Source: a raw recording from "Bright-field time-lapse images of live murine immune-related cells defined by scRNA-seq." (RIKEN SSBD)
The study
The depositors filmed single live mouse cells in bright field (Nikon Ti2-E, 20x objective), then isolated each with an automated cell picker and profiled it by single-cell RNA sequencing, which gave its type. One set covers three cell lines (T cell, leukemia, hematopoietic progenitor); the other, which includes this movie, covers primary peripheral blood mononuclear cells (CD4+ T, CD8+ T and B cells).

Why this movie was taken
It is one of many recordings pairing a live cell's images with its sequenced type; it was not chosen for any event. The cell was typed as a primary CD4+ T cell. Greyscale transmitted light, one focal plane; there is no reporter, and brightness is optical contrast that depends on focus. Single panel, 30 frames, 1 min apart, 0 to 29 min. The field is 32 x 32 µm, enlarged 4x (bicubic) to 0.08 µm per pixel; original sampling was 0.32 µm per pixel. Contrast is fixed; no frames were dropped or averaged. The crop appears re-centred on the cell (inferred), so travel cannot be read. No treatment or stimulus is recorded; medium, temperature and substrate are unknown.

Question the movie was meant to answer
What do the outline and internal bright-field texture of a live CD4+ T cell look like, and do they change over 29 min?

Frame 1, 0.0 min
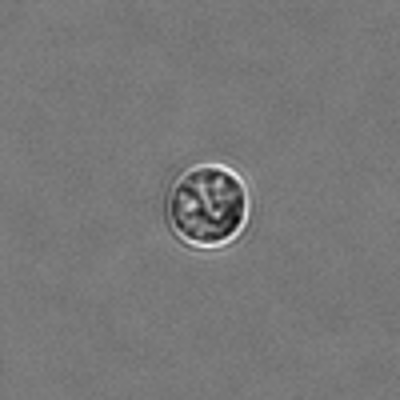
This primary mouse CD4+ T cell looks like a resting lymphocyte: it is nearly spherical, about 6 µm across, with a smooth edge and no visible lamellipodium, uropod or bleb. In naive or resting T cells generally, the nucleus nearly fills the cell, wrapped by a thin shell of cytoplasm holding a few mitochondria, the centrosome and a small Golgi. Beneath the membrane, cortical actin linked by ERM proteins and tensed by myosin II keeps the cell round. Chemokine or integrin signals break that symmetry into a front and a rear for crawling, while antigen receptor signalling spreads the cell against its partner and, over many hours, enlarges it.

No stimulus is recorded here, so the movie asks how steady the outline and interior stay when the cell is simply watched for 29 min. The interior is coarsely mottled, with a rod-like streak and several compact patches. Condensed chromatin in the nucleus probably contributes most of this, with organelles above or below it adding some, but without a label and with contrast that depends on focus, I cannot assign any patch. The intact, sharply bounded edge gives no sign of swelling or fragmentation, though one frame cannot prove viability.

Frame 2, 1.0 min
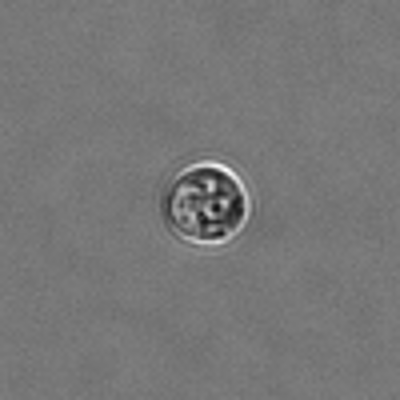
The T cell holds its round shape while its interior pattern is almost completely replaced within one minute. The rod-like streak is gone. A compact dark spot with a bright surround now lies near the centre, and one side has become a paler sector with small dark dots. The diameter stays near 6 µm and the edge stays smooth, with at most a slight flattening on one side, so the cortex has not visibly begun to polarise or spread.

In interphase nuclei generally, chromatin domains move only a fraction of a micrometre per minute, so wholesale chromatin remodelling is unlikely. More probably the loosely attached cell rolled, or its nucleus turned inside it, presenting a different face to the focal plane. Organelle movement could add to this. The rim looks similar, which argues against a large focus shift but not a small one. The paler sector may be a cytoplasmic pocket beside an off-centre nucleus, but this is a guess.

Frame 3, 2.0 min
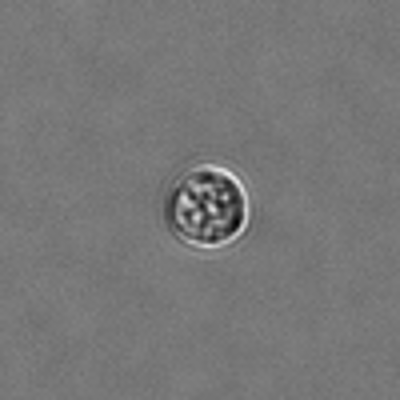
The T cell stays round and about 6 µm across while its interior is redrawn a second time, so the turnover seen in the first minute was not a one-off. The compact dark spot near the centre is gone, and the paler sector has broken into finer bright and dark patches. Only a dark region beneath one side of the edge seems to carry over, and I cannot be sure it is the same structure. The slight flattening has also disappeared, so it was not the start of polarisation.

Repeated turning of a weakly attached cell, or of its nucleus, remains the likeliest cause, with organelle motion adding to it. One-minute sampling is too coarse to follow any patch and prove rotation. The rim is now fainter along one side, so a small focus or tilt change is harder to exclude than before. The loss of the paler sector neither confirms nor rules out a cytoplasmic pocket, since turning could hide one.

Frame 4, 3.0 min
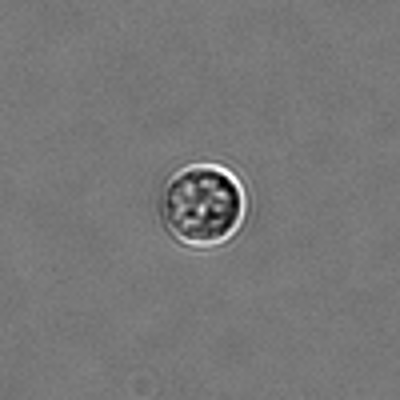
The T cell keeps its round, roughly 6 µm outline through a third interior change, so its cortex shows no sign of polarising or spreading while the contents in focus keep changing. The fine mottling has given way to coarser pale lobes around a small bright spot near the centre, with dark patches beside it. A bright spot lay near the centre a minute ago too, but I cannot show that it is the same structure.

Turning of the cell or its nucleus still fits, as does organelle motion. However, the rim is now brighter and more complete, so a small focus change probably accounts for part of this difference. The dark region beneath one edge has broadened into a crescent just inside the brightest rim. Because that side stays dark while the rest of the interior is redrawn, I now think the region I treated as a possible carried-over structure is at least partly optical shading.

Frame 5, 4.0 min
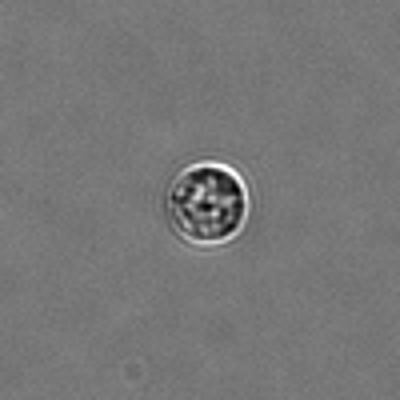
The T cell remains a round, roughly 6 µm, non-spreading lymphocyte while the structures in focus are redrawn a fourth time, again with no sign of a front or rear forming. A compact dark patch now lies near the centre, where a bright spot was a minute ago, with pale lobes around it and new dark spots close to the faint side of the rim. The rim's brightness and asymmetry barely changed, so a focus shift explains less of this step than of the last.

Turning may need no cellular work. By my estimate, Brownian motion alone would rotate a free 6 µm sphere in a watery medium by tens of degrees per minute, and adhesion would reduce this. The texture turnover is therefore not itself evidence of activation or active transport, although organelle motion could contribute.

A pale patch now interrupts the dark crescent, so I read it as shading overlaid by changing cell contents.

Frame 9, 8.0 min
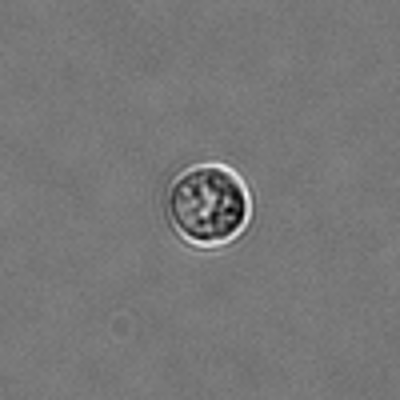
The T cell goes on behaving as a round, unpolarised lymphocyte. Its interior is redrawn at every one-minute step between 4 and 8 min, while its diameter stays near 6 µm. The outline departs only slightly from a circle, with one side faint and a little flattened at 6 min and a shallow corner at 7 min. Both are gone by 8 min, so neither grew into a front or a bleb. A slightly uneven cell turning in place, or brief cortical flexing, could produce them, but they are close to the sampling limit.

The turnover shows no slowing, as expected if random turning rather than a one-time settling drives it. A compact dark spot lies below centre at 6 min, beside centre at 7 min and nearer the shaded edge at 8 min. If it is one structure, its steps of about 1 µm would fit tens of degrees of rotation, though organelle motion or different spots would look similar. The texture also alternates between coarse and fine, so focus probably still contributes.

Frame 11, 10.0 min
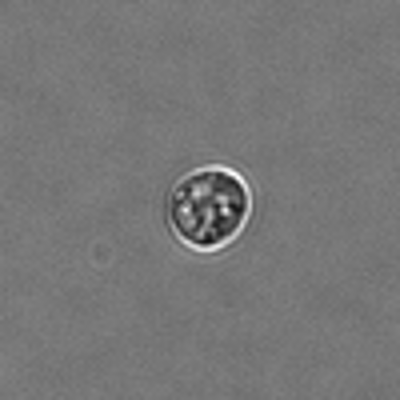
The T cell loses its round profile between 9 and 10 min, becoming a mild oval about a tenth longer than wide with two flattened flanks, the clearest shape change so far. It has no lamellipodium, uropod or bleb, so I do not call it polarisation. Uneven cortical tension from actomyosin could cause it, but so could a slightly non-spherical cell turning its long profile into view. If the oval persists while the interior keeps turning over, cortical reshaping gains support.

The interior is redrawn at both steps. The dark crescent deepens at 9 min and mostly fades at 10 min as coarse bright patches appear, so tilt or focus probably contributes.

A faint ring in the background shifts about 3 µm relative to the cell in each of these two minutes, in a nearly constant direction, after moving 1 µm or less per minute from 5 to 8 min. If it marks a fixed surface, the cell has begun to drift, and rolling at that speed would turn it roughly 60° per minute. But the texture was also changing while the ring hardly moved, so rolling travel is not needed for the turnover. A floating particle would look the same, so drift of the cell remains a guess.

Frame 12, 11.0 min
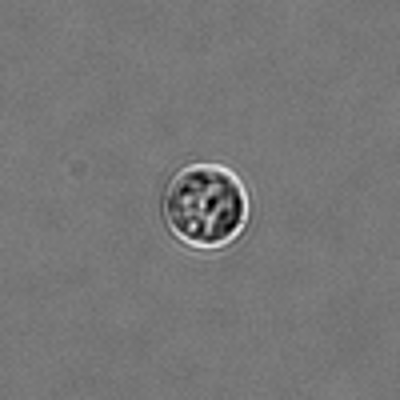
The T cell regains a nearly circular outline within one minute, so the oval at 10 min was not the start of lasting elongation or polarisation. A slightly non-spherical cell turning its long axis toward the viewer would look like this, but so would a brief imbalance in cortical actomyosin tension that relaxed. The oval's failure to persist weakens only sustained reshaping. A tiny notch in the rim is too close to the sampling limit to call a membrane event.

The interior is redrawn again: a compact dark spot beside a bright one now lies near the centre, with a pale forked streak and a bright spot toward the lower edge. The dark crescent returns on its usual side, consistent with shading that varies with focus or tilt.

The faint background ring, if this dim spot is the same object, has shifted about 7 µm relative to the cell, roughly twice as far as in either of the two preceding minutes but in much the same direction. Uneven speed argues against steady rolling; irregular drift of the cell and a floating particle both still fit.

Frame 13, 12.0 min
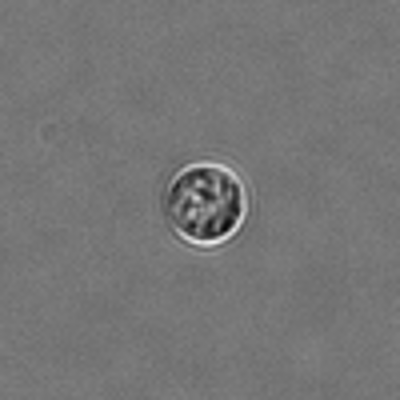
The T cell stays round, near 6 µm across and unpolarised, while the structures in focus are largely replaced again. The forked streak and the bright spot near the lower edge are gone, and finer, weaker patches fill the interior. An oblique dark bar lies just above centre, under 1 µm from the previous compact dark spot. A modest turn could carry one structure between these positions, but the changed shape means it could be a different one.

The rim has also dimmed, most on its usual faint side, so a small focus change probably accounts for some of the softer texture. The notch has vanished, supporting my decision not to call it a membrane event. The crescent remains, darkest toward its lower end, where cell contents may add to the shading.

The background ring, if the same object, moved about 4 µm relative to the cell, once more in broadly the same direction. A shared direction at uneven speed suits irregular drift of the cell, or slow flow carrying a particle past it, and establishes neither rolling nor free diffusion.

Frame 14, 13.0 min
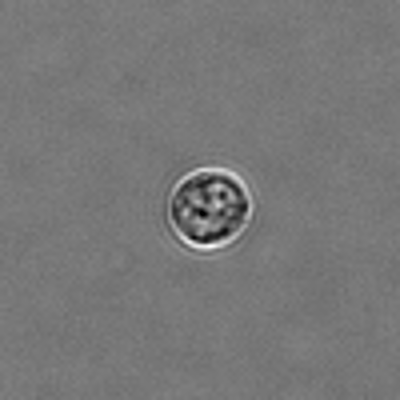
The T cell again departs slightly from a circle, with two opposite flanks flattened to make a mild oval, but it stays near 6 µm across with no lamellipodium, uropod or bleb. A similar oval came and went around 10 min. Its recurrence fits a slightly non-spherical cell repeatedly turning its longer profile into view, although intermittent shifts in cortical actomyosin tension would look much the same. A faint break in the rim at the end of one flattened flank is too close to the sampling limit to call a membrane event.

The structures in focus are replaced once more: the oblique bar has given way to several compact dark spots among pale lobes. The darkest band now lies beneath the lower edge, while part of the usual crescent side is paler, so cell contents probably contribute more to that darkness than fixed shading alone. The rim is more complete, so focus or tilt also changed.

The background ring is no longer discernible, so it offers no further test of rolling.

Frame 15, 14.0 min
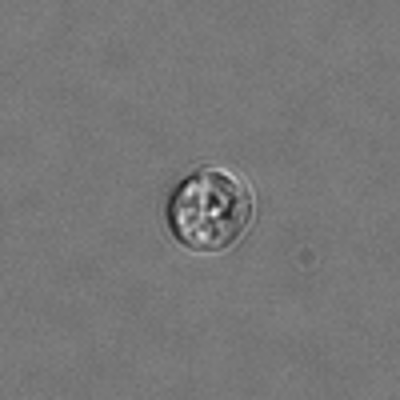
The T cell shows its clearest asymmetry so far: a smooth, pale crescent about 1 µm wide now separates the textured interior from the thin outer edge on one side. A bright inner arc ends where this crescent begins, making a partly doubled contour. The crescent could be cytoplasm beside an off-centre nucleus, turned into view, like the paler sector at 1 min. It could also be a broad, shallow bulge of membrane and organelle-poor cytoplasm, driven by actin growth or by pressure where the cortex has weakened. Whether it persists or extends should help separate these.

I do not yet call it a front. The thick bright rim has become thin, and dark on the opposite side, so focus or tilt changed substantially; that may account for the slightly larger outline and some of the doubling. The interior is again redrawn, with a bright spot between dark patches near the centre. A faint background spot appears, but I cannot link it to the earlier ring.

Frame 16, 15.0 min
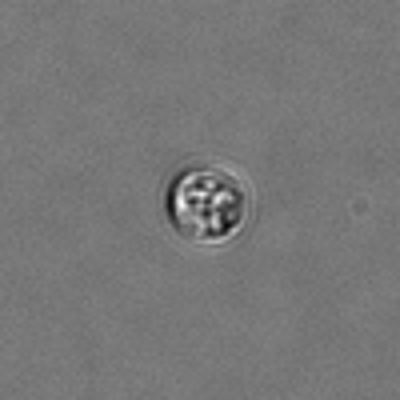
The T cell returns to a compact, nearly circular outline about 6 µm across, so the pale crescent at 14 min did not develop into a front or a growing bleb. A faint outer arc remains on that side, but weak fringes now surround much of the cell, so the arc is probably at least partly diffraction. The rim, however, keeps the weak, one-sided contrast it took on at 14 min, with the opposite edge still dark. The focus has therefore not simply gone back, and refocusing alone is a poor explanation for the crescent closing. A shallow bulge that retracted within a minute, or a cytoplasmic pocket that turned out of view, fits better. Blebs in other cells retract over about one to two minutes as a cortex reforms beneath the membrane and contracts [PMC4632591], but I cannot see that process here.

The interior is redrawn as several compact dark spots between bright lobes, with the darkest patch near the lower edge. Turning remains sufficient to explain this. The background spot, if the same object, shifted about 6 µm relative to the cell, which does not establish rolling.

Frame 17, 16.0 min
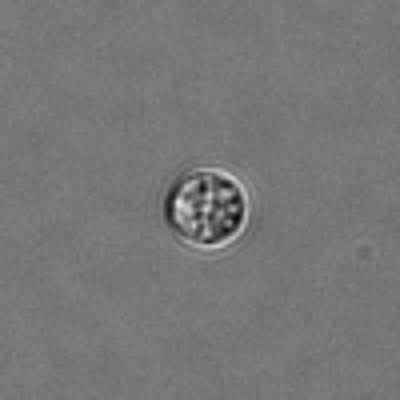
The T cell is again a compact, nearly circular lymphocyte, about 6–6.5 µm across, and its textured contents now reach the edge where the pale crescent appeared at 14 min. One smooth bright rim has replaced the doubled contour there, so no bleb or front survives. An off-centre nucleus turning toward that edge could fill the gap, while refocusing could merge the doubled contour. A shallow bulge that had already retracted is not excluded.

The structures in focus are finer and rearranged: a broken pale streak crosses the middle, and several compact dark spots sit beneath the bright rim. I cannot match them confidently to the previous patches. This could be peripheral chromatin, which is typically condensed in resting lymphocytes, but organelles would look similar. The dark outer edge opposite the bright rim persists, suggesting directional optical shading rather than a stable cell polarity.

The background spot, if the same object, shifted nearly 4 µm relative to the cell, which still cannot distinguish cell drift from particle motion.

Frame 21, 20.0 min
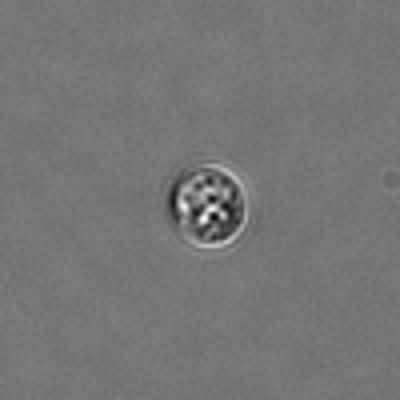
The T cell remains unpolarised, and its interior is redrawn again at 18 and 19 min but less completely at 20 min. Pale parallel bars cross one half at 18 min, then bright lobes flanking a dark spot replace them at 19 min. At 20 min a bright chevron cups a dark spot in nearly the same place, so the lobes probably carried over, as if the cell or its nucleus turned less in that minute. The bars might be elongated mitochondria or the edges of chromatin patches, but they last one frame and cannot be identified.

The cell is nearly circular at 16 min, about a tenth longer in one direction at 18 min, and slightly oval in a similar direction at 19 and 20 min. The earlier ovals lasted one frame. One that keeps its direction while the contents change modestly favours uneven cortical tension, or a nucleus turning inside a steadier cell, over the whole cell simply tumbling, though the faint, one-sided rim blurs the measurement.

A background spot, if it is one object, shifts only about 1 µm relative to the cell from 19 to 20 min. Little relative travel and little turnover fall in the same minute, as they would if drift and turning go together, but one pair of frames cannot establish it.

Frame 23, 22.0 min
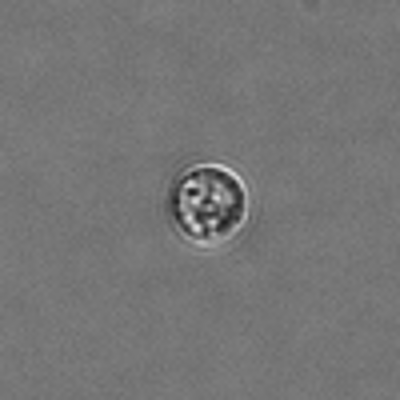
The T cell's mild oval changes direction twice in two minutes. It is longer one way at 20 min, longer roughly at right angles with a slight corner at 21 min, then back near its first direction at 22 min. I therefore withdraw the hint that the oval seen from 18 to 20 min favoured uneven cortical tension. A slightly non-spherical cell turning, brief cortical flexing or changing edge contrast would all fit, and no front, uropod or bleb has formed.

The interior is redrawn at both steps: a bright spot lies near the centre at 21 and 22 min, but its neighbours do not match, so I cannot treat it as one structure. The dark edge opposite the brighter rim deepens, then thins, so focus or tilt still contributes.

The background spot, if one object, shifts about 8 µm relative to the cell in each of these minutes, after barely moving the minute before, when the texture also changed less. Drift of the cell that also turns it would link the two. However, by my estimate Brownian motion could move a micrometre-sized particle that far in a minute, and a free cell of this size several micrometres, so the spot is a poor marker of the substrate and the link stays a guess.

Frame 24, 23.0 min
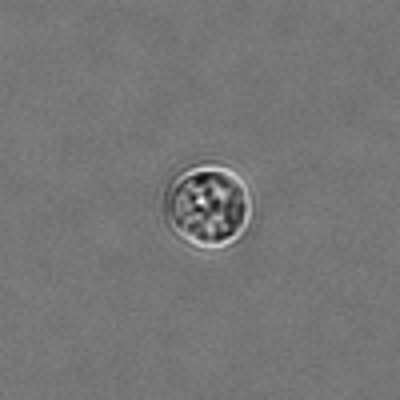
The T cell is back to an almost circular profile, about 6.5 µm across, so the oval at 22 min also failed to develop into a front or a uropod. One lower flank is slightly flattened, but flattening this small has come and gone before. A bright rim now encloses the whole cell, including the side that was dark a minute ago. A focus or tilt change therefore probably explains part of the apparent rounding, and that dark side was not a lasting feature of the cell.

The interior is redrawn, with an intense bright spot near the centre ringed by several compact dark ones. The spot could be the previous central bright spot displaced by about 1 µm, as a modest turn would produce, but its neighbours do not match. A pair of dark arcs enclosing a paler strip has appeared beside one flank. They could be the nuclear margin beside a thin pocket of cytoplasm, or simply condensed chromatin patches; one frame cannot decide.

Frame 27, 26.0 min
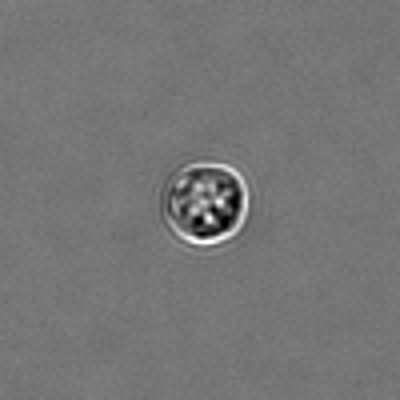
The T cell stays compact, about 6.5 µm across and unpolarised, while its interior is redrawn at each step. At 26 min two flanks are flattened, with a blunt corner between them. Uneven cortical tension could do this, as could a slightly irregular cell turning, and one frame cannot show that it lasts.

The paired dark arcs seen at 23 min are gone by 24 min, so they give no lasting support for a nuclear margin beside cytoplasm. A bright spot is found near the centre at every minute, and by 26 min it lies about 1 µm toward the dark flank. If it is one structure, modest turning or organelle motion could carry it there. Its off-centre position makes simple lensing by a round cell a less complete explanation, but its neighbours change too much to prove continuity.

The rim fades along the dark flank at 25 min and brightens again at 26 min as the patches beneath it darken, so focus or tilt probably contributes, and the darkening need not mean chromatin condensation.

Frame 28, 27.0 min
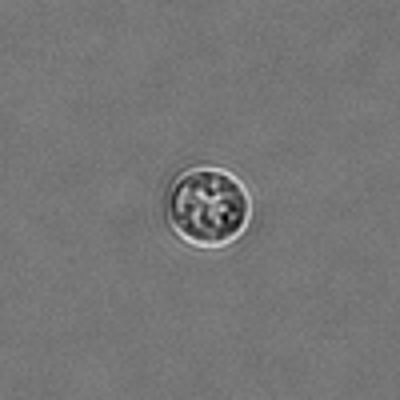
The T cell rounds up again within a minute: the two flattened flanks and blunt corner seen at 26 min are gone, leaving a nearly circular profile about 6.5 µm across. Whatever produced the corner, whether a brief imbalance in cortical tension or an irregular profile turned into view, it was not the start of a front or uropod.

The interior is mostly redrawn. A bright V now cups a dark spot just above centre, and a single compact dark spot beside a bright one replaces the broad dark patches of the lower flank. The V resembles the chevron at 20 min, so one structure might have turned back into view, but a chance likeness is as plausible. A pale strip inside the opposite flank may carry over from 26 min, which would suggest a smaller turn.

The rim and interior have both lost contrast, so focus probably changed. The rapid fading of the dark patches further weakens chromatin condensation as their cause.

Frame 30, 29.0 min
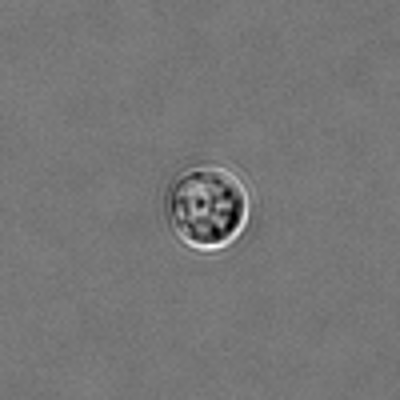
The T cell ends the recording as it began: compact, unpolarised, about 6–6.5 µm across, with no sustained front, uropod or bleb. It is slightly longer than wide in a similar direction at 28 and 29 min, by somewhat under a tenth. Earlier ovals this small reversed or changed direction within minutes, so turning of a slightly uneven cell or brief cortical flexing still covers it.

The interior is largely redrawn at both steps. At 29 min a compact dark spot in a pale surround sits just off centre. A smaller dark spot lay within about half a micrometre of it at 28 min, so one structure may have carried over, but its neighbours changed. A nucleolus, condensed chromatin or an organelle could look like this.

The dark crescent returns on its usual side, now broken by pale streaks, again suggesting directional shading over changing contents. Over 29 min, then, the outline is largely stable while the texture is not, probably through turning and refocusing. A single frame's texture is therefore a poor signature of this cell.

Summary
This mouse CD4+ T cell behaves like a resting lymphocyte with a stable surface and changing contents in view. In resting T cells generally, the nucleus nearly fills the cell, and a tensed actomyosin cortex keeps it round until chemokine, integrin or antigen receptor signals polarise or spread it. Here the bright rim stays about 6–6.5 µm across from 0 to 29 min with no net growth, and no sustained lamellipodium, uropod or bleb forms. Mild ovals appear at 10, 13, 18–22 and 28–29 min; those before the end reverse within minutes or change direction. At 14 min a pale crescent about 1 µm wide opens along one side as focus changes. By 15 min the compact profile has returned, although the altered rim contrast lasts until about 22 min.

The interior is largely redrawn at nearly every one-minute step: most consecutive frames resemble each other little more than frames many minutes apart. A few steps, most clearly 19 to 20 min, keep part of the pattern. Turning of a weakly held cell, or of its nucleus, probably explains most of this, with refocusing and perhaps organelle motion adding to it. By my estimate, Brownian rotation alone could suffice, so the turnover is not evidence of activation.

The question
The movie answers partly. It answers clearly for the outline: the cell is a smooth, near-circular body with a bright rim, similar at 0, 8 and 29 min, with small reversible ovals such as the one at 13 min. The interior is coarsely mottled, with compact dark spots among pale lobes, and its pattern changes greatly: the rod-like streak at 0 min, scattered dark spots at 13 min and isolated off-centre dark spot at 29 min show this. The movie does not show whether the contents reorganised or merely turned, nor which patches are chromatin or organelles. One cell, one plane, one-minute sampling and variable focus leave this open, and a single-cell recording cannot show what distinguishes CD4+ T cells from other types.

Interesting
First, the interior pattern turns over within a minute inside a steady outline. This could be rotation of the whole cell, rotation of the nucleus within it, or organelle motion. A second round CD4+ T cell from the same set turns over about as fast. A third, once it has become irregular with fine radiating processes, keeps its texture from minute to minute, as expected if it is held in place, though its condition is unknown. Here, minutes in which a faint background object moved least relative to the cell also tended to show least turnover, a weak trend over 15 steps that would fit drift and turning going together. I am confident of the turnover but only moderately confident of turning. Second-scale focal stacks with nuclear and surface labels would separate these, and fixed cells, free or tethered, would show how much is passive.

Second, the mild ovals come and go and change direction. They may be a slightly non-spherical cell turning, or brief imbalances in cortical tension. The second CD4+ T cell shows clearer shallow bulges and flat facets that vanish within a minute, so brief cortical flexing is plausible in this preparation. My confidence in either is low, because the differences here approach the sampling limit. Three-dimensional membrane imaging, with and without myosin II inhibition, would test this.

Third, the pale crescent at 14 min could be a shallow, quickly retracted bulge, a cytoplasmic pocket beside an off-centre nucleus, or a focus effect. Because the changed focus outlasted the crescent, optics alone is the least likely, but my confidence in a bulge stays low to moderate. Fast imaging of membrane, F-actin and nucleus would show whether membrane moves outward and actin reassembles beneath it.

